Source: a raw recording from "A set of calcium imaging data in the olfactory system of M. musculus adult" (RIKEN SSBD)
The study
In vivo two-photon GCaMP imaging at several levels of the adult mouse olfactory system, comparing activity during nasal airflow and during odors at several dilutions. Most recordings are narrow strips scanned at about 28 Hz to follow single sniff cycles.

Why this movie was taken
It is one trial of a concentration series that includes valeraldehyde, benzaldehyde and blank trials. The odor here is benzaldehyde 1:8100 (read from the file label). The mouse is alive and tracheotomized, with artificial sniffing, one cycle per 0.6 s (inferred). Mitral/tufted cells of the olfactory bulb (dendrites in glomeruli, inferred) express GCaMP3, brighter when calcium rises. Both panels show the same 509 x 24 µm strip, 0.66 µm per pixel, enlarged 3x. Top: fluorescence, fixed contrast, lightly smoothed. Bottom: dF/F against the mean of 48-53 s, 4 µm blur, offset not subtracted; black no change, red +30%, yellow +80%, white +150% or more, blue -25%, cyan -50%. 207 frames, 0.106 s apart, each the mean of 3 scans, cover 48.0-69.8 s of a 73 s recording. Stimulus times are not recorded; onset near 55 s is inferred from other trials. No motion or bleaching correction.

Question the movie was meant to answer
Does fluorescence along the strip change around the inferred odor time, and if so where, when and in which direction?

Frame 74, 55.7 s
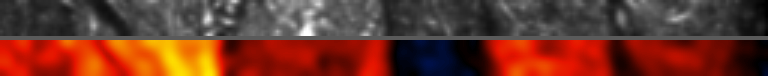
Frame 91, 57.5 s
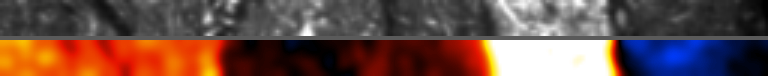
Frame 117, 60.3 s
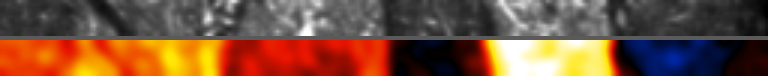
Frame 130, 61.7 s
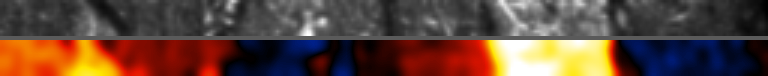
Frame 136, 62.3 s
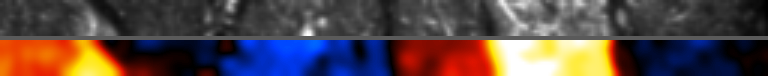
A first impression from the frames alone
One glomerulus stays odor-raised for about 14 s and acquires a large sniff pulse it lacked before. Seen: tuft calcium passes 150% by 56.4 s. It is still about 45% (sniff trough) to nearly 80% (sniff peak) above its mean at 69-70 s, 8 s after the second and large glomeruli lost their raised baseline. Late in the trial it swings about 30 points per sniff, for example 52% to 86% between 67.5 and 67.7 s. Known: slow GCaMP3 decay cannot make calcium rise again each sniff. Inference: renewed sensory drive continues, from odor retained in mucus or tubing acting on high-affinity receptors, or from a lasting gain increase that turns clean air into an effective stimulus. The second option would be a short-term memory of the odor at the glomerular input and is the less expected one. Part of the larger swing could be scaling on a brighter signal.

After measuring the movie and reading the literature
Odor-driven glomerulus keeps pulsing after the odor ends
In one trial in one mouse, a cluster of smell-relay dendrites driven by weak benzaldehyde faded only slowly over about 8 seconds after the odor's inferred end and gained a much larger calcium pulse at each artificial sniff, while most of its neighbours pulsed as before; lingering odor is the likeliest cause but was not measured.

Each artificial sniff moves calcium in the glomerular tufts of this tracheotomized mouse. Does one glomerulus (E, the third) stay active after benzaldehyde 1:8100 and gain a sniff pulse? Yes, in one trial; the test of cause, odor level in the nose, cannot be run on these files.

The first reader's numbers stand: E is still 41-79% raised in the last 1.5 s and swings from 51% to 85% between 67.50 and 67.72 s. It falls with a time constant near 10 s and barely steps at the inferred offset, whereas B in the same frames falls with 0.3 s. The indicator is not what makes E slow.

Before odor E had a 7-10% ripple. By 64-70 s the pulse is 7.4 times larger, the mean 2.3 times, and the peak about 90 ms later. C, D and F change by at most 16% in size and 5 degrees in phase. Three-scan averaging costs only 5% of the ripple, and scaling up the old ripple does not reproduce the new one. Sensor nonlinearity may contribute: another glomerulus raised 2.4-fold showed a 2.6-fold pulse, but the background under E is unknown.

The claim must stay narrow. A raised level with at least threefold pulse growth occurs in 4 of 24 region-trial pairs with odor and 0 of 6 in the blank; for E, 1 of 4 odor trials. Two of the four are in valeraldehyde 1:100, where most of the strip shifts sniff phase, so only their size counts. Two more pairs stay raised with no pulse growth, including A in this movie.

Residual benzaldehyde on a sensitive receptor is the simplest account, about 55%: pulse timing runs on from odor into the after-period, and A stays raised longer after the stronger dose. Against it, E after 1:900 is back at its baseline by 68-70 s with a smaller pulse than before odor. E began that trial brighter and pulsing, so adaptation is possible but not shown. In 3 of the 4 other trials E has a strong pre-odor pulse at a phase like the late pulse here. The after-state therefore resembles one that E can be in beforehand, from carried-over odor or from greater responsiveness to airflow; trial order is unrecorded. Against the second, odor made E's pulse smaller in those trials.

The nearest paper opened, PMC8059884, reports pair-specific slow offsets and concentration-dependent adaptation in glutamate input to tufts. What remains is the growing, phase-shifted pulse, in one glomerulus of one animal. The probable source paper could not be read and may plot this trial.

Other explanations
1. Lasting excitability or gain change, so that odorless airflow drives the pulse: about 25%. For: in Var 1:8100, Bz 1:900 and Var 1:100 (3 of 4 other trials) E already has a strong resting pulse at similar phase (E-D 48-76 deg; late here 50-57) and a higher baseline; dose order in E. Against: those states may be carried-over odor (trial order unknown), and in those trials odor left E's pulse smaller, not larger (0.6-0.8x).

2. Network after-response or disinhibition: about 10%. For: C undershoots after offset here, and late rises exist in Var 1:100. Against: E decays smoothly from within the odor period.

3. Sensor effects: about 7%. Slow decay alone is out (B tau 0.3 s; rises each sniff). Nonlinearity: D in Var 1:100 rose 2.4x during odor and its pulse 2.6x (0.198 to 0.481; 0.044 to 0.114), i.e. scaling, against 7.4x for 2.3x in E. But an unknown background under E could inflate E's ratio, and slower kinetics at high calcium could add delay; not excluded for part of the phase shift.

4. Motion or bleed: about 3%. In-plane ripple at most about 0.1 px in usable windows; tracking failed at the cell body and was noisy in F. Axial motion cannot be measured directly; neighbours B, C, D and F argue against it.

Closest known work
Nearest paper opened: PMC8059884 (passages), glutamate imaging on M/T tufts; prolonged increases returning slowly to baseline after odor offset in some glomerulus-odor pairs, and dynamics that change with concentration, including adaptation at higher dose. Same: pair-specific slow offset, and a plausible basis for the smaller response at 1:900. Left as new, in the passages read: the pulse that grows 7-fold and shifts phase as the plateau falls.

PMC13066794 (passages): mouse M/T dendrites, odor decodable through the 50 s after offset, OFF patterns inverted relative to ON. Differs: E stays raised, not inverted, and sniff phase is resolved here.

PMC13116878 (passages): basal glomerular activity partly from airflow-evoked sensory spiking and slightly from ambient odor; relevant to E's resting pulse.

PMC7378796 (passages): sniff-locking of sensory and output neurons.

Not opened: Patterson et al. 2013 (odor afterimage; PMC3761593 refused); Matsumoto et al. 2009 (persistent mitral discharge), titles only.

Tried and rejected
Rejected as full explanations: slow indicator decay (B tau 0.3 s); multiplicative scaling (7.4x against 2.3x; subtracting the old ripple scaled 1x, 2.3x or 4x still leaves 0.066-0.075 pp); global sniff change in this trial (B, C, D, F steady); saturation or repeated frames.

Not usable: phase cannot separate residual odor from clean-air gain. Phase shifts in Var 1:100 cannot be credited to single glomeruli, because B, C and D also shift by -69 to -117 deg there. Trial order cannot be recovered.

Averaging and excerpting: 3-scan averaging attenuates the 1.67 Hz ripple by only 5%, equally before and after, so it cannot create the change. The dF/F baseline sets the percentages but not the gray pulse. The record ends at 69.8 s, so the final return is not seen. 4 um smoothing mixes signals only near borders.

